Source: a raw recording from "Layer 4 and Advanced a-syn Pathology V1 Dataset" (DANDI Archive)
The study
Alpha-synuclein preformed fibrils, which seed Lewy-like aggregates, were injected into mouse primary visual cortex (V1), and neuronal calcium was imaged there in vivo in layer 4 (3-6 months later) and, in another line, at an advanced stage. The files do not say whether this mouse got fibrils or was a control.

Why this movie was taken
It is one of many runs collected to follow V1 activity, here a visual stimulation run (labelled DG, read as drifting gratings) at 3 months in a live Scnn1a-Cre:GCaMP8s mouse. Stimulus times are not stored. Two-photon imaging of GCaMP8s, mainly in layer 4 excitatory neurons, brighter when they fire; aggregates are not labelled. Left: fluorescence. Right: same field, dF/F against each pixel's 30th percentile in this clip, 0% black to +96% white; fine speckle is noise, embossed edges are motion. The clip covers the first 600 of 1500 raw frames (10 Hz), averaged in fours: 150 frames, 0.4 s apart, 0-59.6 s. Frames rigidly aligned and smoothed; fixed contrast; bleaching uncorrected. Spatial scale not recorded; picture may be rotated or mirrored.

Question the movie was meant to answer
Which labelled neurons change in calcium signal during the run, when, and how are those changes distributed across the field and in time?

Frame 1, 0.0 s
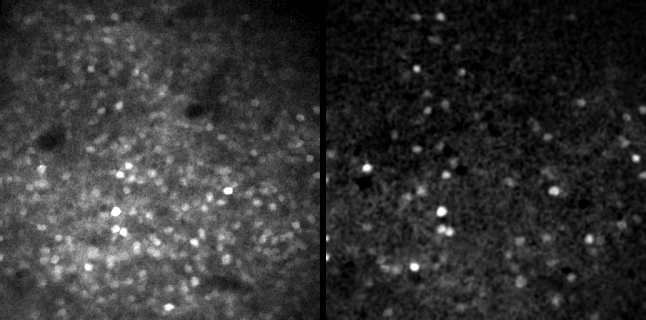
Layer 4 of mouse V1 is the main cortical entry point for visual signals: its excitatory neurons receive input from the thalamus, excite one another, pass activity to layer 2/3, and are held in check by local inhibitory cells that should be unlabelled here. When a labelled neuron spikes, calcium enters through voltage-gated channels and binds GCaMP8s. The indicator rises within a fraction of a second and decays more slowly, so a bright soma reports recent firing, not single spikes. Neurons in mouse V1 typically prefer particular grating orientations and directions, so successive gratings should recruit different subsets. The wider study asks whether alpha-synuclein aggregation disturbs this activity, but this mouse's treatment is unknown.

At the outset the population is sparsely active. Fluorescence shows hundreds of somata in a diffuse haze of neuropil and out-of-focus signal, with dark gaps that are probably blood vessels, yet only a few dozen cells rise clearly above their own baseline. The strongest are scattered among quiet neighbours, although one adjacent pair and a third cell close by are elevated together. A few somata-sized dark patches suggest cells below their usual calcium level. Whether a grating is on, or this is spontaneous firing, cannot be told.

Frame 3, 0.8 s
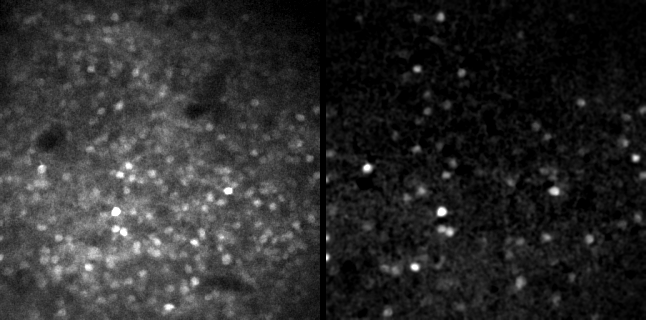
The population is settling rather than recruiting new cells. Over 0.8 s the active set stays almost the same, while many moderately active somata fade, along with the diffuse neuropil signal between them. The decline is gradual across both 0.4 s steps, which suits calcium being cleared and released from GCaMP8s after earlier firing. Because neuropil pools signal from many axons and dendrites, its fall may mean that shared input is waning, perhaps after a stimulus or a brief rise in arousal. A slight focus shift or early bleaching could also dim the whole field.

The drop is uneven between cells. The brightest central soma stays strongly elevated, so it is probably still firing, whereas a cell toward the lower right and one in the upper field weaken by more than the neuropil around them. The adjacent pair dims mostly in step with that neuropil, so its fading says little about its own firing. No clear new onset appears, and the decline shows no wave-like spread. Some dark patches beside bright somata may reflect small tissue shifts rather than cells with unusually low calcium.

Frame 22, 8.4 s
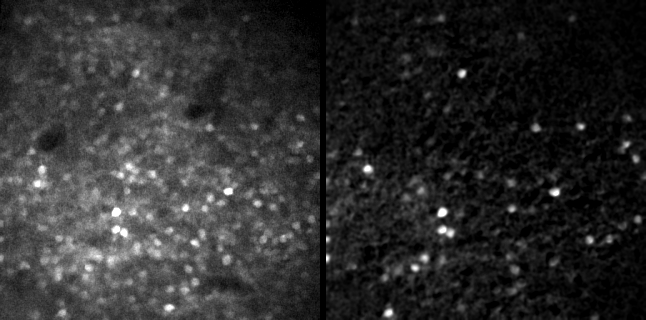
The layer 4 population is now exchanging members around a persistent core, as some cells start firing while others fall silent. The brightest central soma and the strong one on the left stay elevated for over 7 s. That far outlasts the decay of a single GCaMP8s transient, so they are probably spiking repeatedly. In the upper field, one active soma fades by 4.8 s while a neighbour gradually strengthens. A cell near the bottom edge rises by 3.2 s and holds. On the right, another comes on by 4.8 s as a soma above it fades. These staggered, scattered changes argue against one shared surge, and could reflect tuning to successive gratings or spontaneous activity. The adjacent pair also recovers, so its earlier fading was not a lasting shutdown.

One correction: the dark patch beneath the left soma was probably a real cell in a quiet spell. It fills in from about 6 s as a soma there brightens, which implies a high usual calcium level. The last frame contains motion, so its smallest changes are uncertain.

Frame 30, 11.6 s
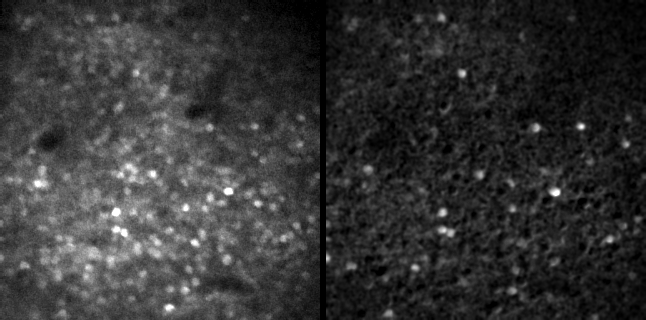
The persistent core is now breaking up, each member on its own schedule. The brightest central soma fades gradually from 8.4 s onward, too slowly to be just calcium clearing after a last spike. Its firing rate is probably tapering, perhaps through adaptation or weakening input. The strong left soma instead holds until about 10.4 s, then loses much of its signal by 11.2 s, as expected if firing drops sharply and GCaMP8s decays. The adjacent pair dims mainly after 10.4 s, and the cell near the bottom edge also weakens.

The bright soma right of centre stays strongly elevated throughout, while a lower-right cell strengthens to about 55% dF/F by 10.8 s. A cell in the middle of the field, up and to the right of the fading central soma, jumps only at 11.6 s, when the tissue moves, so that gain is uncertain. Losses therefore outnumber gains, but there is no common shutdown. Differing tuning or input could explain this, though stimulus timing is unknown. The slightly raised neuropil signal at 11.6 s also coincides with motion, so it is weak evidence for renewed shared input.

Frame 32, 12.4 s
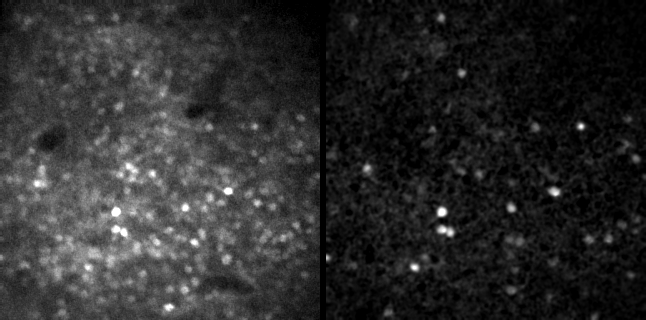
Several neurons that were falling silent brighten again, so the apparent break-up of the core was at least partly a lull. The brightest central soma climbs in two steps over 0.8 s, and the adjacent pair below it brightens with it, as do the left soma and a cell further down and to the left. A soma to the right of this cluster also rises step by step. GCaMP8s signal builds this way when new spikes add calcium faster than it is cleared. The near-simultaneous rise could mean shared input, perhaps from a grating these cells prefer, or local recurrent excitation. However, the tissue moved at 11.6 s and the image is still blurred at 12.4 s, so displacement may have deepened the dip and exaggerated the recovery.

The gain is selective. The mid-field flare of 11.6 s has already gone and the active soma in the upper field fades, while the strong one right of centre dims only slightly. Neuropil signal stays raised at 12.0 s but drops by 12.4 s, so a field-wide surge cannot explain the recovery.

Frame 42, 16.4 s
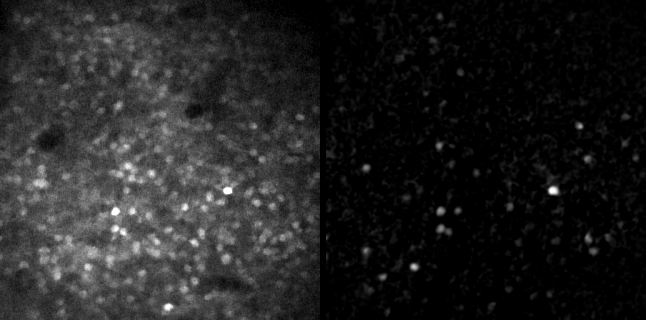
Layer 4 recruits a second set of neurons, first together and then in a stagger, before quieting. At 13.2 s at least four scattered cells start within one 0.4 s step: a soma above the brightest central one, one near the lower left, one toward the lower right and one in the upper left field. The lower-right cell peaks near 14.0 s, while the central soma's immediate right-hand neighbour builds until about 14.8 s. These fast rises and slower declines fit bursts of spiking followed by calcium clearance. The shared start suggests a common drive, perhaps a grating or a change in arousal, with later differences reflecting each cell's own input. The tissue is moving at 12.8-14.4 s, but these rises are large and confined to certain cells.

The central soma and adjacent pair stay strong until about 14.4 s, then weaken, so their recovery lasted only a few seconds. The soma right of centre instead strengthens from 15.2 s, showing that it is still firing hard. By 16.4 s neuropil signal has dropped abruptly and many early cells dim with it. Reduced shared input could do this, but vessel outlines and other fixed structure change too, so a shift in depth probably contributes.

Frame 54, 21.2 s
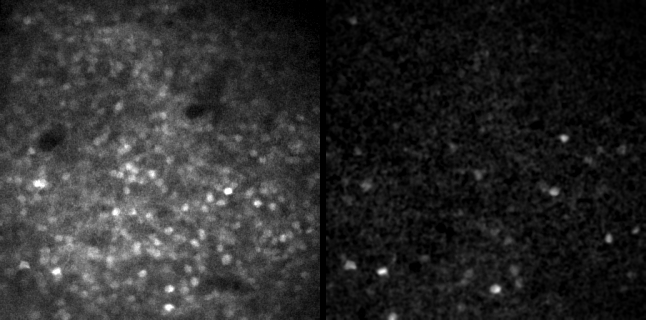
Layer 4 loses most of its early active set and is left with a sparser, scattered one. Neuropil signal reaches its low at 17.2-17.6 s, and by 18.8 s the central soma, its right-hand neighbour, the adjacent pair and many other early cells are near baseline. Cells standing clearly above their surroundings fall from about nine to two or three by 17.2-18.0 s and stay at six or fewer to 21.2 s. Waning drive and calcium clearance could do this, and neuropil signal partly recovers without these cells. But vessel outlines and inactive tissue also change and do not revert, so a small lasting shift in depth probably took some cells out of focus. Elsewhere, somata change brightness little over a few microns [PMC7318612], so real silencing probably contributes too.

The soma right of centre fires hard through 18.4 s, then declines over about 2 s to half its peak and holds. An upper-field cell gives a brief transient near 19.6-20.4 s. A cell up and to the right of that soma, and another just above the bottom-edge soma, strengthen by 21.2 s, probably reflecting different tuning or spontaneous firing.

Two lower-left cells light up by 18.8 s and persist. The crescent-shaped one was already modestly active near 9 s, so exposure by the shift alone does not explain its rise.

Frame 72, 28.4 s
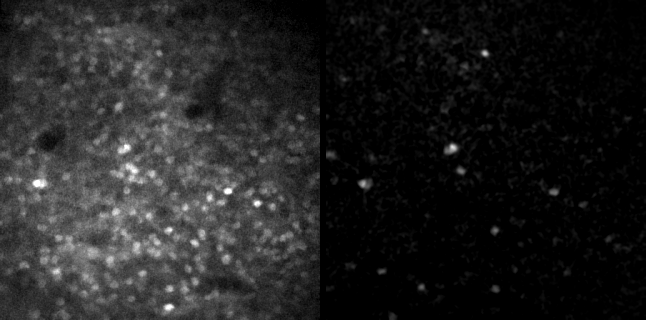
Activity passes through the layer 4 population again, with each cell following its own time course. A left soma just below the strong early one brightens from 21.2 s, with a touching partner on its right, and stays bright through 27.2 s, so it is probably spiking repeatedly. It, not the early soma, is the left soma from here on; the early one stays near baseline. Meanwhile the two lower-left cells peak near 22-23 s and fade over several seconds, too slowly for GCaMP8s decay alone, which suggests that their firing tapers. The vessel outlines stay stable as they fade, so they were probably truly active even if the earlier shift helped expose them.

The cell above the bottom-edge soma dips, recovers to a peak near 26.0 s, then quiets. An upper-field cell switches on by 26.0 s. Above the central cluster, two touching somata take turns: the left one comes on at 24.0 s and declines slowly, and the right one fires strongly from 27.6 s, with a weaker cell below them. Neuropil signal falls again by 28.4 s, so these central gains are cell-specific, perhaps reflecting grating preference or spontaneous drive.

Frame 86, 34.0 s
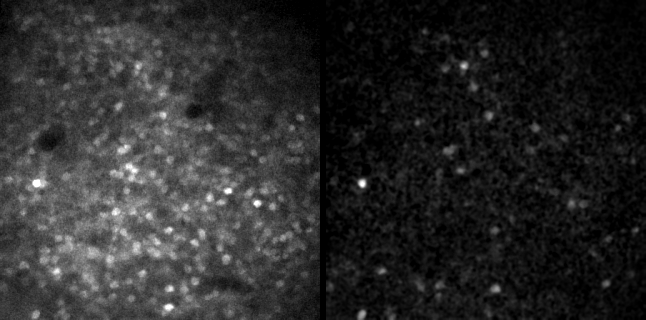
Layer 4 activity changes hands again: the central and right-hand cells wane as others fire near the left and bottom edges, then in the upper field. The soma right of centre gives a transient near 29.2 s and declines over several seconds. The soma above the central cluster tapers more slowly, and the upper-field cell active at 28.4 s dims by 30.4 s.

The left soma dips at 29.2 s, strengthens by 30.4 s and stays bright to 34.0 s, so it is probably spiking repeatedly. Its signal becomes more compact, which could mean an adjoining cell fell quiet or the tissue shifted slightly. The cell above the bottom-edge soma peaks at about 30.4-32.0 s, and another at the bottom left edge switches on by 31.2 s and persists. Two upper-field cells follow from about 32-33 s.

Neuropil signal rises and falls, dipping at 29.2 and 33.2 s. The left soma stays strong through the second dip, so its sustained activity is not just field-wide brightening; differing tuning or local input could explain the handover.

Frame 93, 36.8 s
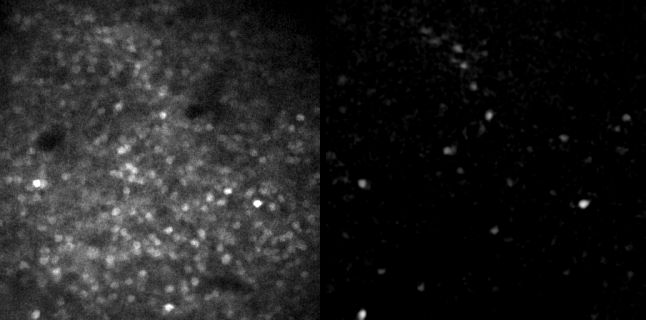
Layer 4 shifts firing from the left soma to a cell on the right, then loses much of its background activity. The right-hand cell builds from 34.4 s, is strong by 35.2 s and still bright at 36.8 s, so it is probably spiking repeatedly, while its weaker left neighbour fades. The left soma weakens from about 35.2 s over more than a second, suggesting tapering input or adaptation. The cell above the bottom-edge soma is quiet by 36.0 s, but the one at the bottom left edge brightens and holds.

Shorter bursts overlap this handover: two cells near the right edge peak around 34.8 s, one below centre at 35.2 s, and one in the upper field at 36.0 s, consistent with separate drives.

Neuropil signal falls first in the lower field, from about 36.0 s, and everywhere by 36.8 s. Shared input may be waning, but a vessel outline changes too, so tilt or focus drift could create this gradient. The persistently bright cells stand out against it.

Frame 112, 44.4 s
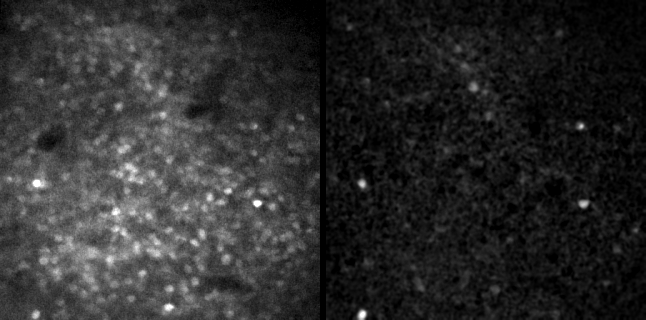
Layer 4 narrows to a few persistently active neurons, then gains new ones as background activity returns. The cell at the bottom left edge, active since about 31 s, stays bright throughout, so it is probably spiking repeatedly. The right-hand cell also persists, dipping near 41.6 s, recovering, then weakening by 44.4 s. The left soma strengthens at 38.0 s, falls almost to baseline by 40.8-42.0 s and fires again by 44.0 s, so its tapering was another lull.

The right member of the touching pair above the central cluster gives another burst that peaks at 39.6 s, as two upper-field cells peak near 40.0 s. All three then decline, most of them near baseline by 42 s. By 44.4 s, the cell above the right-hand one, also active in the first 16 s, and another in the upper field have switched on.

Neuropil signal nearly vanishes at 40.4-41.6 s, then returns abruptly at 42.0 s and climbs across the field. This recovery weakens lasting focus drift or bleaching as the cause of its earlier fall and could mean returning shared input, though motion blurs the 44.4 s frame.

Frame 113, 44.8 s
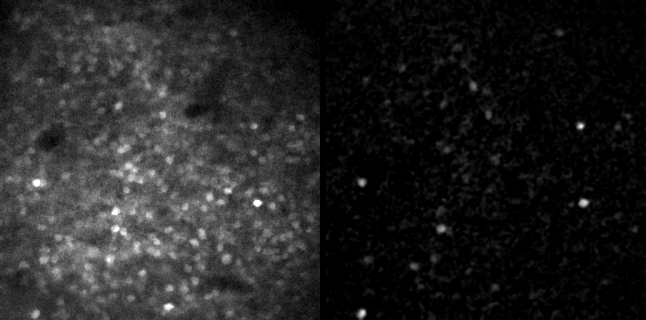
Layer 4 brings back members of its early active group while background activity drops again. The left member of the adjacent pair below the central soma, near baseline until 44.0 s, rises clearly by 44.8 s, and the early cell further down and to its left begins more weakly. One 0.4 s step is enough for GCaMP8s to report a new burst of spikes, so both have probably just started firing, perhaps through shared input. But the tissue also shifts at this step, and these cells had vanished together during an earlier shift, so a small change in depth may have helped bring them back into view. The preceding motion blur could also have hidden an earlier start.

The persistent cells mostly hold: the bottom-left-edge cell stays bright though it starts to dim, and the cell above the right-hand one strengthens, while the left soma and the upper-field cell dim slightly. The right-hand cell is round and bright again, so its weakening at 44.4 s was probably at least partly motion. Neuropil signal falls sharply as the image steadies, so the case for returning shared input at 44.4 s is weak.

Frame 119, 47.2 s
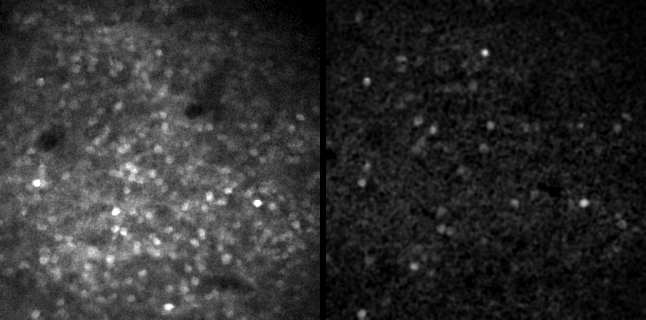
Layer 4 now recruits a scattered group of neurons almost together, a more synchronous onset than any before it. Neuropil signal nearly vanishes at 45.2 s and partly returns at 45.6 s, when two neighbours above and left of the field's middle begin to rise. By 46.0 s both are clearly active, and two cells to their right, one to their upper left and another in the upper field have come on. About seven cells start within one 0.4 s step, more than chance alignment of separate bursts would give, so a common drive is likely, perhaps a new grating these cells share a preference for or a spontaneous event. Most dim by 46.8-47.2 s, as expected after a short burst, while the upper-field cell outlasts them. The central soma, both members of the pair below it and the cell further down and left also strengthen through 46.4 s, and the strong left soma of the first seconds begins to return.

Other cells keep their own schedules. The bottom-left-edge cell and the cell above the right-hand one lose about half their signal by 46.0 s, through tapering firing or the recent tissue shift, whereas the right-hand cell stays bright. A cell near the upper left edge builds until 47.2 s, when the raised background makes small changes unreliable.

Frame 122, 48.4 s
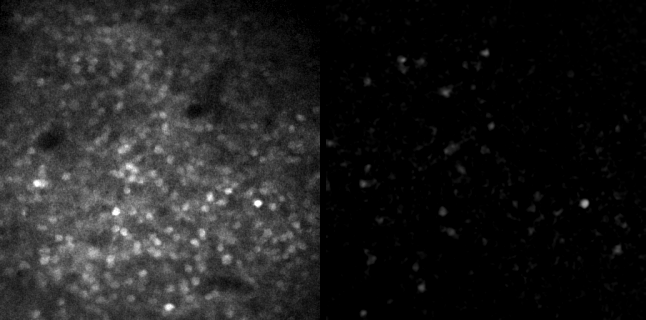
Layer 4 passes activity from the group recruited near 46 s to other scattered neurons, then its background signal collapses. The two neighbours above and left of the field's middle fade by 48.0 s, consistent with GCaMP8s releasing calcium after a short burst. Meanwhile a cell in the upper left field, with a weaker neighbour, one below and to their right, and one nearer the middle rise from 47.6 s, perhaps through different tuning or spontaneous drive. A dark patch beside the second of these suggests tissue shift, so its onset is less certain.

The longer-lasting upper-field cell and the one near the upper left edge taper, but the right-hand cell holds, so it is probably still spiking. The brightest central soma keeps a modest rise.

Neuropil signal persists to 48.0 s, then almost vanishes in 0.4 s. Shared input may have dropped, but so abrupt a field-wide loss could be partly focal, and it makes the weaker somatic declines uncertain.

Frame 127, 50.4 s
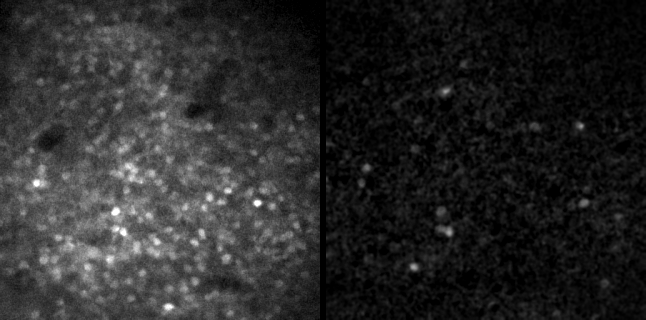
Layer 4 drops to its quietest background so far, then recruits a small scattered group as that background returns. Neuropil signal is almost absent at 49.2-49.6 s, while the right-hand member of the adjacent pair below the central soma brightens from 49.2 s. Its rise against a falling background is probably new spiking in that cell.

At 50.0 s its partner begins to rise, and the central soma recovers a modest signal. A soma farther down and to the left, the early left soma just above the present one and an upper-field cell also strengthen through 50.4 s, when the cell well above the right-hand one comes on clearly. All but the upper-field cell belonged to the active core of the first 16 s, so part of that group is firing again, more weakly. This near-joint onset could reflect shared input, perhaps a grating or local recurrent drive, but the field-wide rise and an image shift at 50.4 s exaggerate it. The right-hand cell falls to its lowest near 49.6 s and only partly rebounds with the background, so its long firing is probably tapering.

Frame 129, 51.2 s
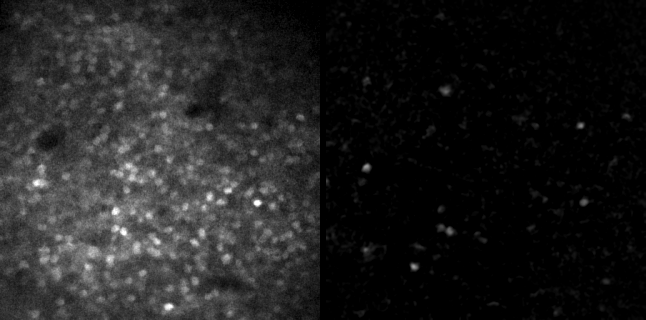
Layer 4 keeps the small group recruited near 50 s firing while its background activity falls away again. Neuropil signal drops in both 0.4 s steps and is almost absent by 51.2 s, yet the cell just above the left soma strengthens, so it is probably adding new spikes. The cell below and left of the adjacent pair, the upper-field cell and the one well above the right-hand cell remain clearly active. Their persistence shows that the near-joint onset was not just field-wide brightening, and supports real recruitment of these cells.

Other members weaken. The adjacent pair dims slightly, while the central soma loses most of its modest gain and the left soma also fades; falling input and calcium clearance could explain both, as could the background drop. The right-hand cell holds at 50.8 s but loses about a third of its signal by 51.2 s, so its long firing is still waning. Faint patches at lower left appear as vessel outlines change, so a focal shift may have exposed them, and may deepen the neuropil loss.

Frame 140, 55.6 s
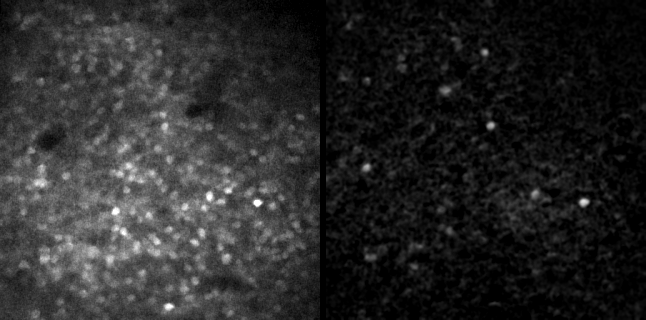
Layer 4 briefly re-engages the central cluster, then recruits again the scattered group that fired together near 46 s. Neuropil signal nearly vanishes at 52.8-53.2 s and partly returns by 53.6-54.0 s. As it returns, the central soma and the left member of the adjacent pair brighten to a peak near 54.0 s, probably through shared input or local recurrent drive. They fade by 55.6 s, as expected after a short burst of spiking.

At 54.4 s a cell above the field's middle, with a weaker neighbour, and the upper-field cell of the 46 s burst switch on, and three other members of that burst rise more weakly with them. The repeat of the same cells suggests a common drive, perhaps a shared grating preference, rather than coincidence. The two main cells persist through a renewed dip in neuropil signal at 54.8 s and are still active at 55.6 s, so this is not just field-wide brightening. The cell above the left soma outlasts all these swings, so it is probably spiking repeatedly.

The right-hand cell nearly goes quiet at 52.8 s but fires strongly by 54.0 s and brightens further by 55.6 s, so its tapering was another lull. A cell to its left also strengthens again, amid locally raised neuropil that may reflect nearby input or tissue shift.

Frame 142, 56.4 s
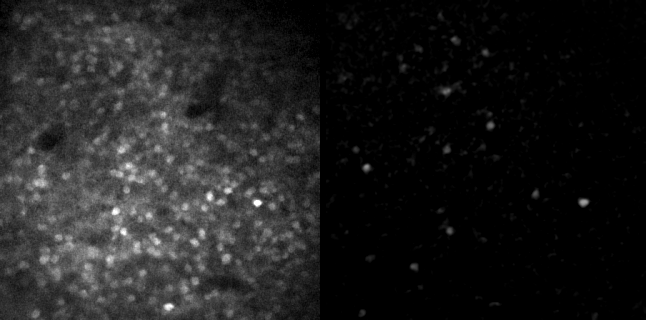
Layer 4 loses its background activity again while a sparse set of neurons keeps firing and a few join. Neuropil signal fades over 0.8 s, first in the lower field by 56.0 s and then almost everywhere by 56.4 s. Shared input may be waning, but the same lower-field-first order appeared near 36 s, so a recurring tilt or focus drift is also possible.

Against this falling background, a cell just above the field's middle switches on by 56.0 s and holds, a lower-left cell strengthens, and another brightens in the upper field, so these probably added new spikes. The right-hand cell and the one above the left soma stay bright, consistent with continued spiking. The main cells recruited by 54.8 s instead dim step by step, as expected if firing tapers and calcium clears from GCaMP8s, though the background loss contributes.

The cell left of the right-hand one weakens but outlasts the haze around it, so its activity was not just local neuropil.

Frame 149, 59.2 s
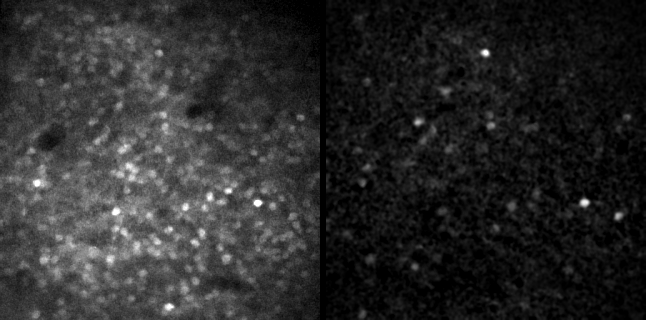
Layer 4 intensifies firing in two separate parts of the field as an older member falls back. The upper-field cell of the 46 and 54 s bursts, fading through 58.0 s, rises by 58.4 s, while neuropil signal is still low, and becomes one of the brightest cells by 58.8-59.2 s. It has therefore probably begun a new burst, not just followed the background. Other members of the same group rise with it, including a cell down and to its left that builds from 58.4 s and the cell above the field's middle. This third recruitment of largely the same cells supports a shared input or a common grating preference, though coincidence remains possible. A neighbour below and right of the right-hand cell, outside the group, is clearly on by 58.8 s. The right-hand cell itself strengthens by 56.8-57.2 s and holds, consistent with continued spiking.

The cell above the left soma falls to about a third of its earlier signal by 58.4 s, then partly recovers, so its long firing is weakening rather than clearly over, while the left soma recovers only faintly. Neuropil signal returns, dips at 57.6-58.0 s and rises again by 58.8 s, leaving the weaker late changes uncertain.

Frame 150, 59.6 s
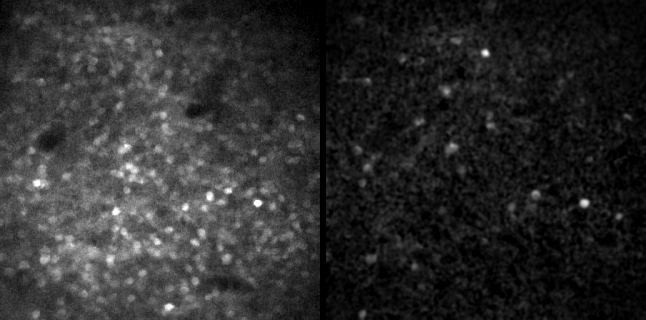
Layer 4 is still exchanging active neurons as the clip ends. The right member of the touching pair above the central cluster, with its partner weakly active, roughly doubles its signal in one 0.4 s step, and a cell just left of the early right-of-centre soma brightens too. GCaMP8s rises fast enough for both to have just begun new bursts, but the image shifts slightly at 59.6 s, so the exact size of each gain is uncertain.

The cell down and to the left of the bright upper-field one loses much of its signal, and the neighbour below and right of the right-hand cell weakens. Their close onsets therefore probably marked short bursts, now ending as calcium clears. The upper-field and right-hand cells stay strong, consistent with continued spiking.

Over the minute, many cells were active for the first 16 s and few at a time afterwards, mostly on separate schedules, with one small group recruited together more than once. Part of the early change, and of the later partial return, coincides with shifts in tissue depth. Without stimulus times, grating tuning and spontaneous drive cannot be separated, and nothing here indicates an alpha-synuclein effect.

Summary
Layer 4 excitatory neurons receive thalamic and recurrent input, and their spikes raise calcium that GCaMP8s reports. The main change is a switch from a larger, persistent active set to a sparser, changing one. Before 16 s about 17 cells at a time (13-22) stood more than 30% dF/F above their surroundings: the central cluster, a left soma, the soma right of centre and others. At 13.2 s several more started together. By 17-18 s only two or three remained, and about five on average thereafter. Lower-left, lower left-side, bottom-edge and upper-field cells then took turns from 18 to 44 s, and the right-hand cell fired from about 35 s to the end, with lulls. Members of the early core returned more weakly from 44.8 s. Seven cells started together at 46.0 s, and most of that group was recruited again near 54.4 and 58.4-58.8 s.

The tissue moved at 11.6-14.4 s. Vessel outlines and inactive tissue changed lastingly, most near 16.4 s, and shifted slightly again near 44.8 s, so small depth changes probably contributed to the loss and partial return of the early cells. Somata tolerate a few microns of depth change better than fine processes do [PMC7318612], so real changes in firing probably contribute too. Neuropil signal swung by more than 10% either way. Fine structure dimmed less than half as much, so these swings are mostly diffuse signal rather than a uniform change in image brightness.

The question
The movie answers this partly. It shows clearly which strong cells change and when: the early core until about 16 s, the bottom-left-edge cell from 31 to 46 s, the right-hand cell from 35 s, and the 46 s group with its repeats. Active cells are scattered among quiet ones, with no wave and mostly separate schedules, from bursts of a second or two to many seconds of activity. Changes that coincide with tissue shifts near 12-18 and 44-46 s cannot be read as firing alone. Weak changes are further limited by the per-pixel baseline, which understates cells active most of the time. Tuning to gratings and any alpha-synuclein effect cannot be judged without stimulus times and treatment.

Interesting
1. Six scattered cells in the upper half of the field fire together at 46.0 s, and most do so again near 54.4 and 58.8 s. They stay correlated when the 46 s burst is left out (mean r 0.39, above time-shifted controls but only near the top 5% of random late-active sets). They may share a grating preference; in superficial mouse V1, similarly tuned cells connect more strongly [PMC5746254]. Confidence is moderate that the group recurs, low on cause. Stimulus times and all 1500 frames would test it.

2. Most of the early core disappears within about 2 s around a lasting tissue shift, and only some of it returns after 44.8 s. This could be a change of depth, a change of behavioural state that both moves the brain and alters firing, or both. Confidence is high that the image structure changed, low on the balance. A vessel dye, running and pupil records, and a z-stack would separate these.

3. A soma near the bottom edge is bright in every fluorescence frame yet stays within about 9% above its baseline in dF/F. It may have high indicator expression, chronically raised calcium or tonic firing. Because it saturates the fluorescence display, only dF/F can show its constancy, and that view hides falls below baseline. Calcium-lifetime imaging or targeted recording, then histology for aggregates, could separate these.

